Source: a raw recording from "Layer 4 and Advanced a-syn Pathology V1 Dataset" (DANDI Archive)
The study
Alpha-synuclein preformed fibrils, which seed Lewy-like aggregates, were injected into mouse primary visual cortex (V1), and neuronal calcium was imaged there in vivo months later. The collection follows layer 4 activity at 3-6 months and, in another mouse line, an advanced stage of pathology.

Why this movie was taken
It is one of many runs, not chosen for its content, and may be uneventful. Live Scnn1a-Cre:GCaMP8s mouse, 5 months after injection; the file does not say whether it received fibrils or was a control. Two-photon imaging of GCaMP8s, mainly in layer 4 excitatory neurons; it brightens when they fire and does not label aggregates. The run is labelled DG, read as drifting gratings; stimulus times are not stored. Left: fluorescence, fixed contrast. Right: dF/F of the same field against each pixel's 30th percentile in this clip, 0% (black) to +116% (white); fine speckle is noise, embossed edges are tissue motion. Excerpt of 59.6 s, 150 frames, 0.4 s apart, each averaging 4 raw frames (10 Hz); rigidly aligned, smoothed, not corrected for bleaching. Scale not recorded; the view may be rotated or mirrored.

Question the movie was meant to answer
Which cells, if any, change in calcium signal during this run, when, and are changes shared or independent?

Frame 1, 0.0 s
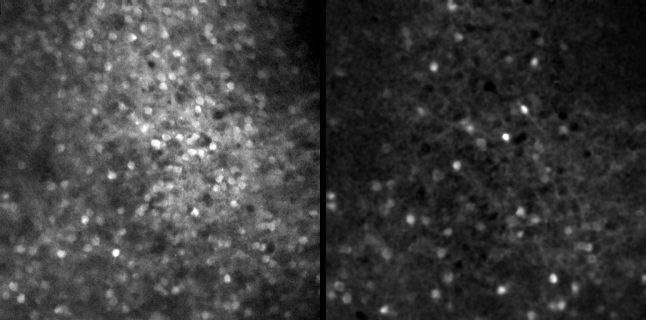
Layer 4 of mouse V1 is the main cortical entry point for visual input: its small, densely packed excitatory neurons receive thalamic axons and excite one another and layer 2/3, while inhibitory neurons, mostly unlabelled here, keep their firing sparse. When a cell spikes, calcium enters through voltage-gated channels and binds GCaMP8s, so the soma brightens quickly and then fades over roughly a second or less as calcium is cleared. Drifting gratings should recruit cells according to orientation, direction and retinal position. The study asks whether alpha-synuclein seeding alters this activity, but the reporter does not show aggregates and this animal's treatment is unknown.

At the start the population is already active, but sparsely. About thirty round somata scattered among hundreds of labelled neurons stand clearly above their surroundings, a few near the top of the dF/F range, while most neighbours do not. One strongly active cell appears continuous with a thin process, probably a dendrite carrying calcium too. The neuropil is raised as well, by about 16% across much of the field, so a diffuse, shared input to the labelled dendrites and axons may be under way while only a minority of somata fire strongly. Many cells that are bright in raw fluorescence barely stand out in dF/F, so their brightness probably reflects expression or resting calcium. Dark round gaps are probably vessels or unlabelled cells. One frame cannot separate grating responses from spontaneous firing.

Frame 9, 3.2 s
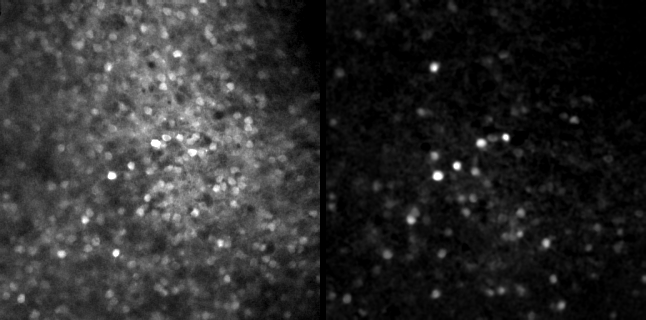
A new ensemble has joined the sparse activity, densest near the field's centre but with members across the layer, and its onsets and durations are staggered. Between 1.2 and 2.0 s roughly two dozen neurons rise, nearly half of them in and just below the central group. One of these peaks around 1.6 s and is already fading by 2.8 s, while its neighbour reaches the top of the dF/F range by 2.0 s and is still there at 3.2 s. Another cell climbs more slowly and stays high. Since GCaMP8s fades fairly quickly, the sustained cells probably keep spiking, whereas the transient ones probably fired short bursts. By 2.4 s about forty somata are active at once, more than at the start.

Meanwhile, several cells active at the start have returned toward baseline, but two or three strongly active ones persist, so the active set turns over only partly. The close timing suggests shared input, perhaps a grating change or recurrent excitation; the differing time courses argue against one uniform event. Neuropil dF/F has fallen from its starting level by 0.4 s, holds at about 10% while the ensemble forms and drops again by 3.2 s, so no diffuse rise heralds this recruitment. Tissue motion at 0.4 and 1.6 s blurs the finest comparisons.

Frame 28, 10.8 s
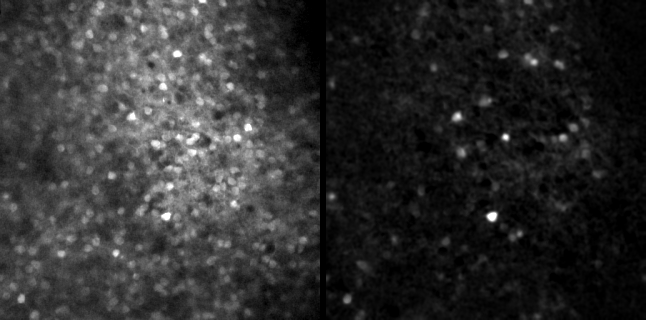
The early ensemble runs down, and three further shared volleys follow in turn, each with a raised neuropil signal. The central neurons that were near the top of the dF/F range at 3.2 s weaken by 4.4 s and are around half by 5.6 s. Their decline over a second or more, at differing rates, probably reflects tapering spiking as well as calcium clearance and indicator decay.

About twenty neurons then rise within 5.6-6.0 s. Several of them, including the cell that had peaked first in the early ensemble, had fired before, so part of that ensemble is recruited again. A second, smaller group strengthens at 7.6-8.0 s, including one long-active cell above the centre. After a quiet spell around 9.6 s, a mostly different set rises at 10.0-10.4 s, one neuron below the centre to the top of the range. Changing gratings could produce such volleys with changing membership, but spontaneous population events would look similar.

Neuropil rises at each volley, to about 6, 9 and 11%, and sinks to near zero between the first two and before the third. That fits shared synaptic input reaching many processes while relatively few somata fire. One compact central neuron stays high throughout, suggesting sustained firing or slow calcium clearance, and it is not paced by the volleys.

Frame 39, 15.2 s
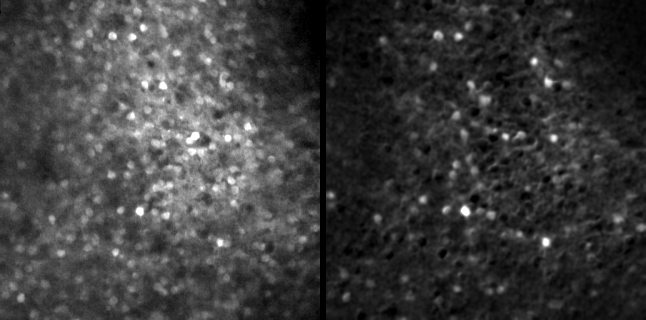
The active set turns over in steps, some by single neurons and some by small groups together. The strongly active cell below the field's centre stays near the top through 13.2-14.0 s and has fallen to about half by 15.2 s. Two adjacent neurons to one side of the centre rise together by 11.6 s and have dropped well below half by 13.6 s. A third, beside them and only modestly raised until then, jumps at 14.0 s. Neighbouring layer 4 cells can thus take turns, as expected where rodent V1 intermixes orientation preferences with only weak clustering [PMC4974656], though stimulus times are needed to test tuning.

The replacement set starts with one neuron near the fading lower cell, which rises between 13.2 and 13.6 s and holds. Several scattered cells then rise together at 14.0 s, and others, including two near the upper edge, by 14.8-15.2 s, so close timing here points to shared drive as well as individual turnover. A changed grating or spontaneous recruitment could both explain this. The compact central neuron remains raised but is dimmer by 15.2 s. Neuropil climbs steadily from 14.0 s to about 15% at 15.2 s; the embossed texture in that last frame is tissue motion, but the overall rise is also present in the raw fluorescence and had begun in the steadier frames before it.

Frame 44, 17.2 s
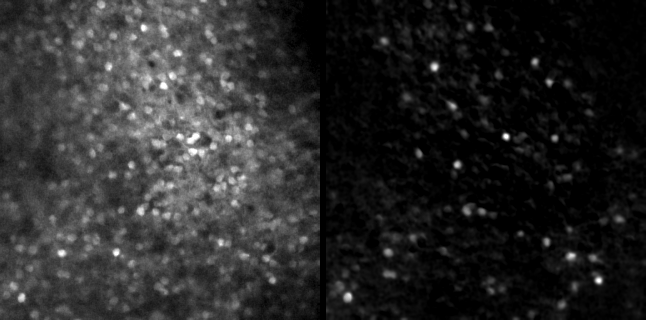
Layer 4 enters its most sustained shared activation so far: for about 1.6 s, from 15.2 to 16.8 s, neuropil dF/F stays near 15-18% and some thirty to forty somata are raised, while membership shifts underneath. The bright cell below the field's centre holds through 16.4 s, weakens by 16.8 s and is at about half by 17.2 s. One neuron beside the centre and another above it peak around 15.6-16.4 s and then fade, whereas two neighbours near the upper edge that were bright at 15.2 s drop one after the other by 16.0 s.

Replacements start before these cells finish: a peripheral neuron brightens by 16.4 s, two near the opposite side strengthen by 16.8 s, and another reaches high dF/F at 17.2 s. The compact central neuron brightens again after its dip, which suggests renewed firing rather than slow clearance alone.

Diffuse neuropil dF/F then collapses across the field between 16.8 and 17.2 s while several somata stay bright, as if shared input had ended and the best-driven cells fired on or still held calcium. The tissue is displaced through much of this episode, which may distort its size. It is still displaced at 17.2 s, though, when the neuropil is already low, so displacement alone does not explain the rise.

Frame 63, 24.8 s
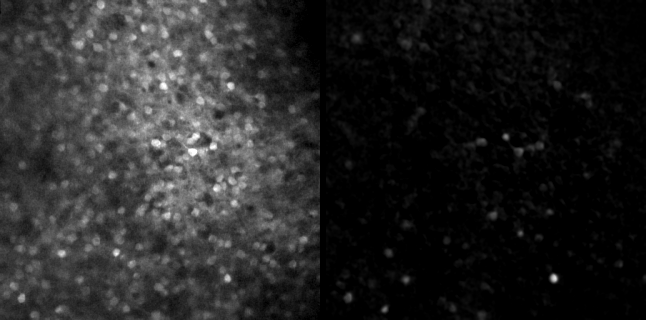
Layer 4 passes from a well-populated active set to a much quieter state, broken by one small volley and one re-activated responder. Most cells active at 17.2 s weaken by 18.4 s. The strong neuron above the centre stays high at 18.4 s and is fading by 19.6 s, while the pair near the lower edge declines over the same period, so the shutdown is staggered.

A neuron farther above peaks near 20.0 s, dims to about a third by 21.2-21.6 s and is bright again at 22.4 s before nearly disappearing by 23.6 s, suggesting two bursts. Its second rise belongs to a brief, scattered volley at 22.0-22.4 s in which around a dozen neurons brighten modestly with a slight neuropil rise and then fade. A lower neuron that was active at the start of the run and had gone quiet switches on in the same volley. Unlike the others it stays high through 24.8 s, probably by repeated spiking. The compact central neuron dims, recovers by 23.2-23.6 s and dims again, independently of it.

Lower shared drive, such as a gap between gratings or a less effective one, could explain the lull, as could a change in arousal. Modest rises beside the central dark gap at 24.8 s may partly be motion.

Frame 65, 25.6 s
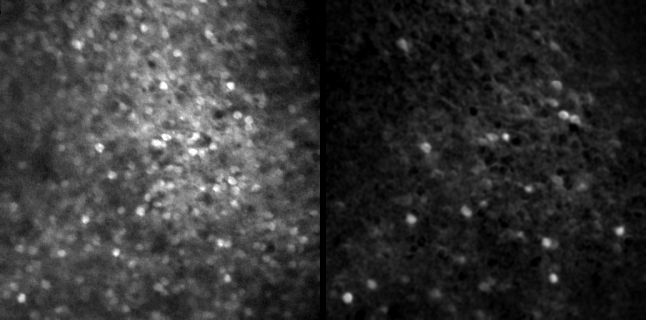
The lull ends abruptly as layer 4 recruits a new, spatially scattered ensemble within about 0.8 s. Diffuse neuropil dF/F rises across much of the field by 25.2 s while few somata have changed. By 25.6 s about a dozen previously quiet neurons are bright, including two close neighbours near one side and several isolated cells on the other. One lower neuron was already rising at 25.2 s.

Neuropil leading most somata fits a shared input that excites many fine dendrites and axons but drives only a subset of cells to strong spiking. That is what a grating onset could do, though an arousal change could also lift the diffuse signal. The tissue texture is essentially unchanged at 25.2 s, so an axial shift is an unlikely cause. The tight soma onsets, unlike most of the earlier staggered replacements, favour shared drive.

The sustained lower neuron persists but weakens, the compact central neuron brightens again, and a cell near the lower corner climbs steadily. Most of the modest rises beside the central gap have faded, so they were brief or partly motion.

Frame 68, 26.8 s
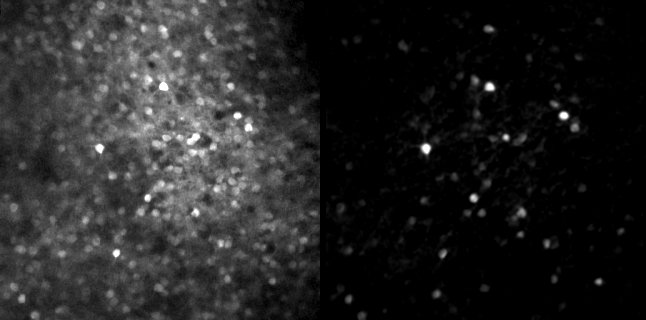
Layer 4's broad activation narrows to a few strongly firing neurons as the diffuse drive drops away. By 26.0 s, two cells already raised at 25.6 s, one toward each side, climb to the top of the dF/F range. A neuron above the centre and another below it, barely raised before, also jump, and smaller neighbours flank the lower one. Several other early responders dim at once, so the shared onset gives way to cell-specific firing.

Neuropil dF/F is still raised at 26.0 s, falls by 26.4 s and is nearly absent by 26.8 s, while three somata stay near the top and the lower one weakens. Those three probably keep spiking after the broader input wanes, as well-tuned cells might during a grating, though slow calcium clearance or the tissue motion at 26.0-26.4 s could contribute. The compact central neuron fades slightly.

Two touching neurons beside one of the strong cells also trade places. The one that brightened at 25.6 s dims by 26.0 s just as its immediate neighbour, dark until then, brightens sharply and holds. Cells in direct contact can thus join the same volley a few hundred milliseconds apart.

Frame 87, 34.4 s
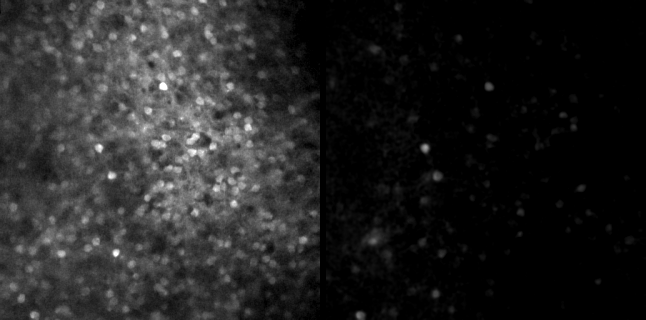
Layer 4 runs down from its three strong responders in a fluctuating decline, with small new recruitments before another lull. The neurons above the centre and toward one side drop between 28.0 and 29.6 s. The first of these climbs back to high dF/F around 31.2 s before fading again, so it fires a second bout. The third, on the opposite side, stays near the top of the range through about 31.2 s, falls to a moderate level by 32.4 s, brightens briefly at 33.6 s and is still raised at 34.4 s. GCaMP8s fades much faster than this, so that cell probably keeps spiking at a varying rate, perhaps through intrinsic excitability or lasting drive.

Two scattered groups are recruited meanwhile. At 30.0 s several lower neurons rise together with a slight neuropil rise, and at 30.8-32.0 s others follow, mostly in the upper half, including one near the upper edge and one with a faint process. Both groups have largely faded by 33.2 s. At 33.6 s a neuron beside the persistent one switches on, and a diffuse patch below brightens, probably an out-of-focus cell or local neuropil; both are still visible at 34.4 s.

The compact central neuron is lost in the background by about 31.6 s, so its long elevation was sustained activity that could end.

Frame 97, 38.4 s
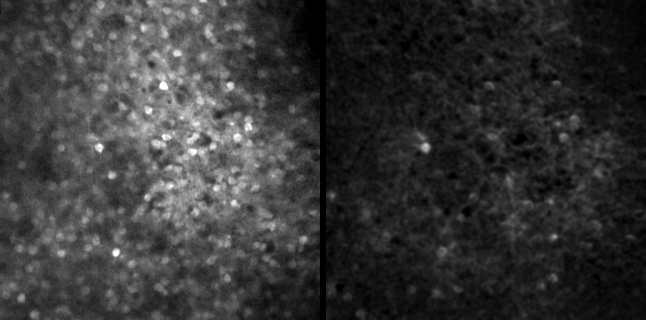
Layer 4 fires another brief shared burst, falls nearly silent, then shows a broad neuropil rise. Neuropil dF/F rises at 34.8 s while only a few somata have changed, and by 35.2 s about a dozen scattered neurons have brightened, including two beside the central dark gap and a strong one below them. Neuropil is back near zero by 35.6 s while several somata hold and a few lower ones strengthen, so diffuse drive again leads and the somata outlast it, as at 25-27 s. Most cells dim by 36.4 s and are nearly lost by 37.2-37.6 s, so this ensemble probably stops spiking and clears its calcium, without a new set taking over.

Of the adjacent pair at 34.4 s, one fades by 35.2 s; the other dims but stays above baseline, then rebounds at 38.4 s with a short process beside it, suggesting renewed firing.

At 38.4 s neuropil rises widely, by about 12% within one 0.4 s step. Roughly ten to twenty somata begin to brighten modestly with it while many others remain dark within it. Shared synaptic input that is so far subthreshold for most of these cells would do this. The tissue texture changes very little, so an axial shift is the less likely explanation.

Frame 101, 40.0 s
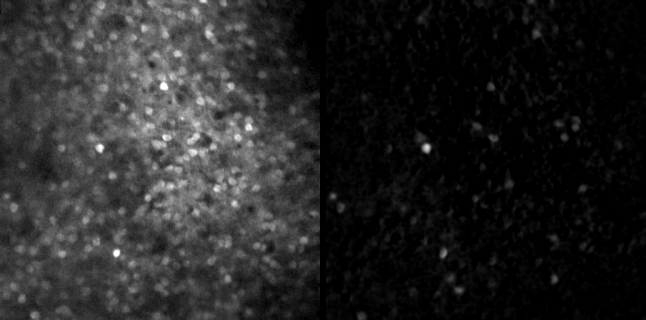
Layer 4 turns the broad neuropil rise into another brief, sparse volley of firing. By 38.8 s more than a dozen scattered neurons brighten, including a cluster of three toward one side of the central gap, and the rebounding neuron nears the top of the range. Neuropil dF/F falls by 39.2 s while many somata hold, repeating the order seen at 25-27 s. A volley following within 0.4 s further supports shared synaptic input as the cause of the rise at 38.4 s.

Recruitment is not fully synchronous: one member of the cluster and a cell below it peak at 38.8 s and then fade, whereas a cell beside the gap and another farther below strengthen only at 39.2-39.6 s. Most weaken by 40.0 s, probably as spiking stops and calcium clears, though tissue motion there may exaggerate the drop. The rebounding neuron stays bright, so it probably keeps spiking.

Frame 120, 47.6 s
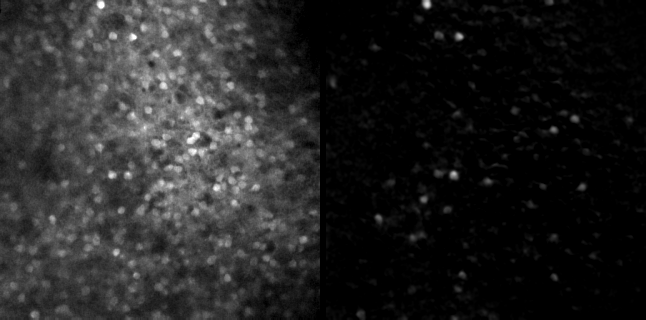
Layer 4 goes through a brief lull, then recruits successive sparse sets that only partly overlap. The rebounding neuron weakens by 41.2 s and has largely faded by 44.0 s. Neuropil dF/F rises by 42.4 s with only a few strong somata, including one near the upper edge that dims gradually, is still moderate at 44.0-44.4 s and is gone by 45.2 s. Neuropil rises more strongly at 43.6 s and again at 44.4 s, and over those steps around a dozen neurons brighten, several of them in the lower half of the field. One of these stays raised at 45.2 s after the diffuse signal has disappeared. This order again fits shared synaptic drive outlasted by a few spiking cells, although the tissue also moves at 43.6 s.

Another set strengthens by 46.4 s, when about twenty neurons rise. A cell at the very upper edge, climbing since 43.6 s, reaches the top of the range and remains bright at 47.6 s, probably through repeated spiking; two neurons toward one side brighten, then fade. In a side-by-side pair, one soma dims as its neighbour brightens by 47.6 s, so close neighbours fire independently. Textured neuropil at 46.4 s is partly tissue motion, making the size of this wave of diffuse drive uncertain.

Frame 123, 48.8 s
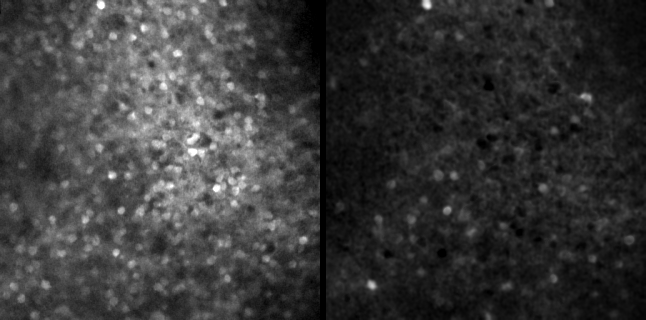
Layer 4 receives another widespread diffuse activation while only a few neurons visibly fire. The sparse set from 47.6 s is already fading by 48.0 s, including the pair near the upper edge and two cells toward one side. Neuropil dF/F then rises faintly at 48.4 s and clearly, to about 13%, across most of the field by 48.8 s. One neuron near the lower corner starts climbing a step earlier, at 48.4 s, and becomes bright, and a cell toward one side, with a short extension, appears only at 48.8 s.

Many soma-sized spots stay near zero dF/F within the raised neuropil, and several match neurons that are bright in raw fluorescence. Those cells are labelled but not measurably recruited, which argues against a uniform gain change and fits shared input that leaves most somata below spike threshold. The tissue texture is unchanged in this frame, so an axial shift is unlikely.

The upper-edge neuron stays near the top throughout, probably still spiking independently, while the brighter member of the side-by-side pair fades and its neighbour rises until the two match.

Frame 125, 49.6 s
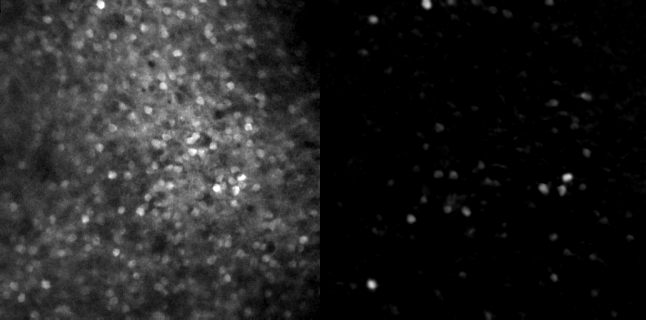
Layer 4 converts the diffuse activation into a sparse volley of firing, strongest in a compact group of neurons. By 49.2 s, three close neighbours below and to one side of the central dark gap are bright. One was already modestly raised at 48.8 s, while the other two were near baseline, and one of these reaches the top of the range. Around twenty neurons elsewhere also rise by 49.2 s, so the volley is not purely local.

Neuropil dF/F is still raised at 49.2 s but gone by 49.6 s, while the trio remains bright, though weaker. The trio's clear rise in raw fluorescence supports real calcium entry and strengthens the reading of shared synaptic drive followed by selective spiking. Tissue motion at 49.2 s, and perhaps an axial shift, may exaggerate the neuropil drop.

Timing still differs between cells: one lower neuron rises sharply at 49.2 s and is weaker by 49.6 s, just as its neighbour, bright at 48.8 s, fades steadily. The upper-edge and lower-corner neurons stay high, probably still spiking.

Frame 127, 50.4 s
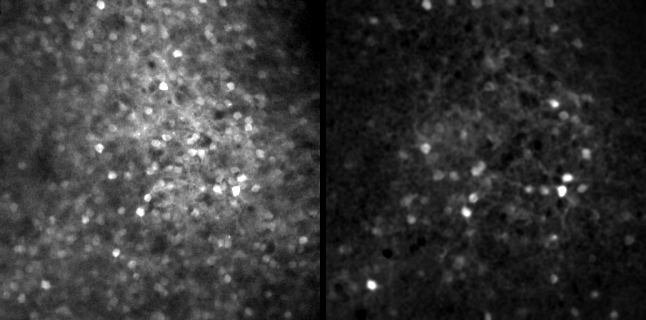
Layer 4 fires a second, comparably broad volley before the first has fully faded. The trio dims through 50.0 s with only faint neuropil around it. By 50.4 s, diffuse dF/F jumps across most of the field and two of the trio rebound to the top of the range, while the third stays moderate, so cells recruited together need not be re-engaged together. Other neurons that were dim at 50.0 s also brighten within this 0.4 s step. They include a touching pair below and to the other side of the central gap, whose members had been weakly recruited in the first volley, while two lower cells and one above the trio strengthen sharply.

Fine processes now stand out, including one running away from the brightest trio cell, probably dendrites or axons carrying calcium. Neuropil and somata rise together here, so the sampling cannot show which led. The tissue hardly moves between 50.0 and 50.4 s, and cells beside the gap brighten slightly in raw fluorescence with the rest of the field. The rise is therefore probably a real increase in calcium rather than displacement. A grating change or a surge in arousal could each supply such shared drive.

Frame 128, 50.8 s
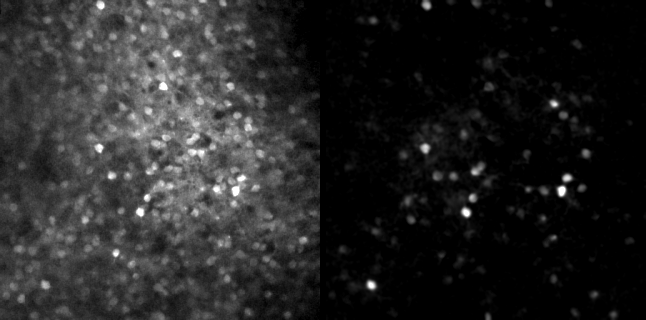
Layer 4 loses its diffuse activation within one 0.4 s step, while the neurons recruited by the second volley mostly stay active. Neuropil dF/F falls from raised to near zero across almost the whole field, and raw background fluorescence dims with it. The brightest trio cell and the lower of the two strong lower neurons remain at the top of the range, and a cell to the far side of the touching pair even strengthens slightly. These cells probably keep spiking, or carry a larger calcium load that takes longer to clear.

Moderately active somata, including the touching pair, dim only modestly; part of that drop may be lost neuropil signal overlying them rather than reduced firing. The fine processes largely fade, including the one running down from the brightest trio cell, although its soma stays bright. Brief synaptic drive outlasted by selective firing fits again. The tissue texture is steady across the fall, which argues against a change of imaging plane, though so complete a drop in 0.4 s is probably near the limit of how fast GCaMP8s can follow.

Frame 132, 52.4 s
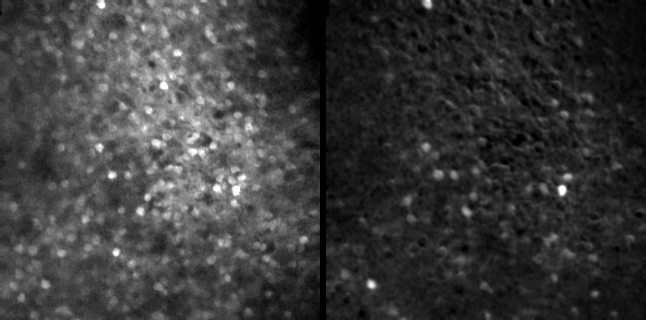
Layer 4 lets the second volley run down gradually, with each neuron fading at its own rate and no clear replacement set. The lower strong neuron leaves the top of the range and is only moderate by 52.4 s. The touching pair fades faster, while two separate neurons beside it hold their level, one even strengthening slightly through 52.0 s. In the trio, one soma stays at the top throughout while its adjacent partner dims steadily. Such spread, over more than a second, suggests that spiking tapers in most cells and continues in a few, although large calcium loads also clear slowly. The upper-edge and lower-corner neurons also remain bright, the latter after a modest dip.

Neuropil dF/F returns faintly at 52.0 s and more strongly at 52.4 s, without a matching volley of somata. Renewed subthreshold drive could cause this, but the accompanying tissue motion, strongest above and around the central gap, leaves it unproven; movement-related arousal is another possibility.

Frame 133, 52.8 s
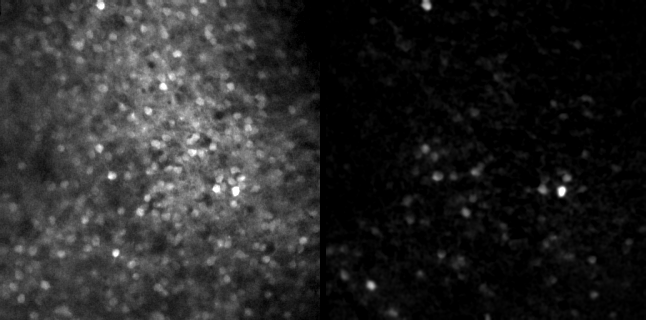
Layer 4 loses its diffuse signal in one 0.4 s step, leaving a small set of active neurons and no clear new volley. Neuropil dF/F drops to near zero as the motion texture around the central gap disappears. Unlike the rises at 25 and 38 s, this one was not followed by widespread somatic firing. Tissue displacement may have added to it, but at 17.2 and 26.4 s the tissue was displaced at least as much without raised neuropil, so brief shared input that stayed subthreshold for most somata remains at least as good an explanation.

The brightest trio cell stays at the top of the range, so its calcium is probably sustained by continued spiking. Its adjacent partner dims again, while the third trio member brightens despite losing the surrounding neuropil signal, suggesting a little renewed firing, although return to focus could also restore it. Nearer the centre, one neuron of a side-by-side pair dims more than the other, while a cell just beyond them holds or rises slightly. The upper-edge and lower-corner neurons persist, the latter weaker, consistent with independent decay.

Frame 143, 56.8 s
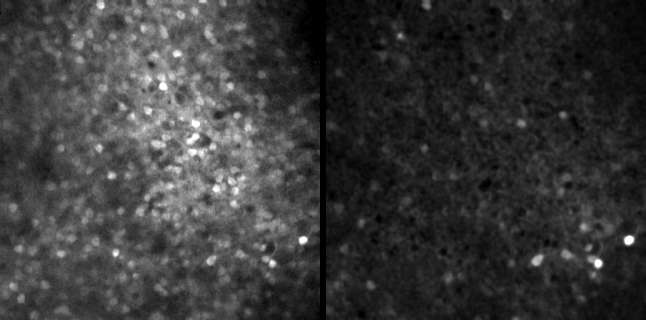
Layer 4 hands activity from the lingering second-volley cells to a new scattered ensemble, then begins recruiting again. Neuropil dF/F rises across the field at 54.0 s, with many somata dark within it but about twenty already brightening. By 54.4 s neurons above the centre, beside the central gap and farther out are at their peak, and they are still strong at 54.8 s when the neuropil has gone. This fits shared drive that is outlasted by selective spiking, as a grating could produce. Most fade by 55.6-56.0 s, while a soma just above the gap brightens late.

The upper-edge and lower-corner neurons, which had been dimming, jump back at 54.0 s with the new volley and then decline, and the brightest trio cell falls away over the same second, so their long elevations were finite. A neuron near a peripheral dark gap takes over as the sustained responder. Its fine process, probably a dendrite carrying calcium, curves around the gap.

An outer neuron, modestly raised since 55.6 s, jumps at 56.4 s and reaches the top of the range at 56.8 s, when neuropil rises again across the field. Here a single cell starts ahead of the diffuse signal. A lower cell bright at 54.0 s rebounds too, suggesting repeated drive. The tissue texture is steady at 56.8 s, so an axial shift is unlikely to have revealed it.

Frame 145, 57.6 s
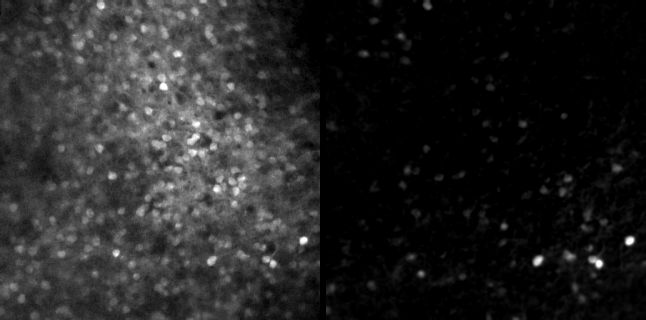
Layer 4 again turns diffuse activation into sparse firing, this time strongest in a few neurons around the peripheral dark gap. Neuropil dF/F weakens by 57.2 s and is almost gone by 57.6 s. Over the same steps, a lower neuron that was moderately active at 56.8 s reaches the top of the range at 57.2 s and is still high at 57.6 s, while a small soma touching the sustained responder peaks at 57.2 s and then dims. The outer neuron and the sustained responder hold near the top, so these cells probably keep spiking after the shared input wanes.

Other recruitment is broad but modest: about seventeen neurons rise at 57.2 s, among them one of the earlier trio, and most fade at once. A neuron between the lower cell and the gap peaks then and dims, as does a cell above the gap, whereas an isolated soma that rises at 57.2 s persists. The process curving around the gap fades before its probable parent soma, as expected if thin neurites clear calcium faster. Some tissue motion at 57.6 s may exaggerate the neuropil drop.

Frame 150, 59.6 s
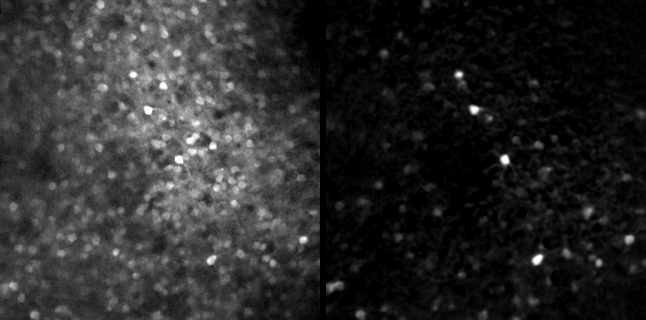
Layer 4 ends the clip by recruiting three neurons one after another while the previous set runs down. The cell above the centre jumps by 58.4 s, a second, nearer the centre, reaches high dF/F by 58.8 s, and a third beside the central gap goes from faint to bright by 59.2 s. Neuropil peaks at 58.8 s, so here it does not lead the first soma. Staggered spiking within a shared drive fits, but three cells cannot establish a propagating sequence. All three also brighten in raw fluorescence, and thin processes, probably dendrites, extend from the second and third, supporting real calcium entry over an axial shift alone.

Around the peripheral gap, the outer neuron and the sustained responder fade steadily, while the lower neuron dips at 58.0-58.4 s and regains the top by 58.8 s, probably by renewed firing. Neighbours sharing one episode therefore part ways at the next. Diffuse signal largely subsides by 59.6 s, but the three new cells stay active.

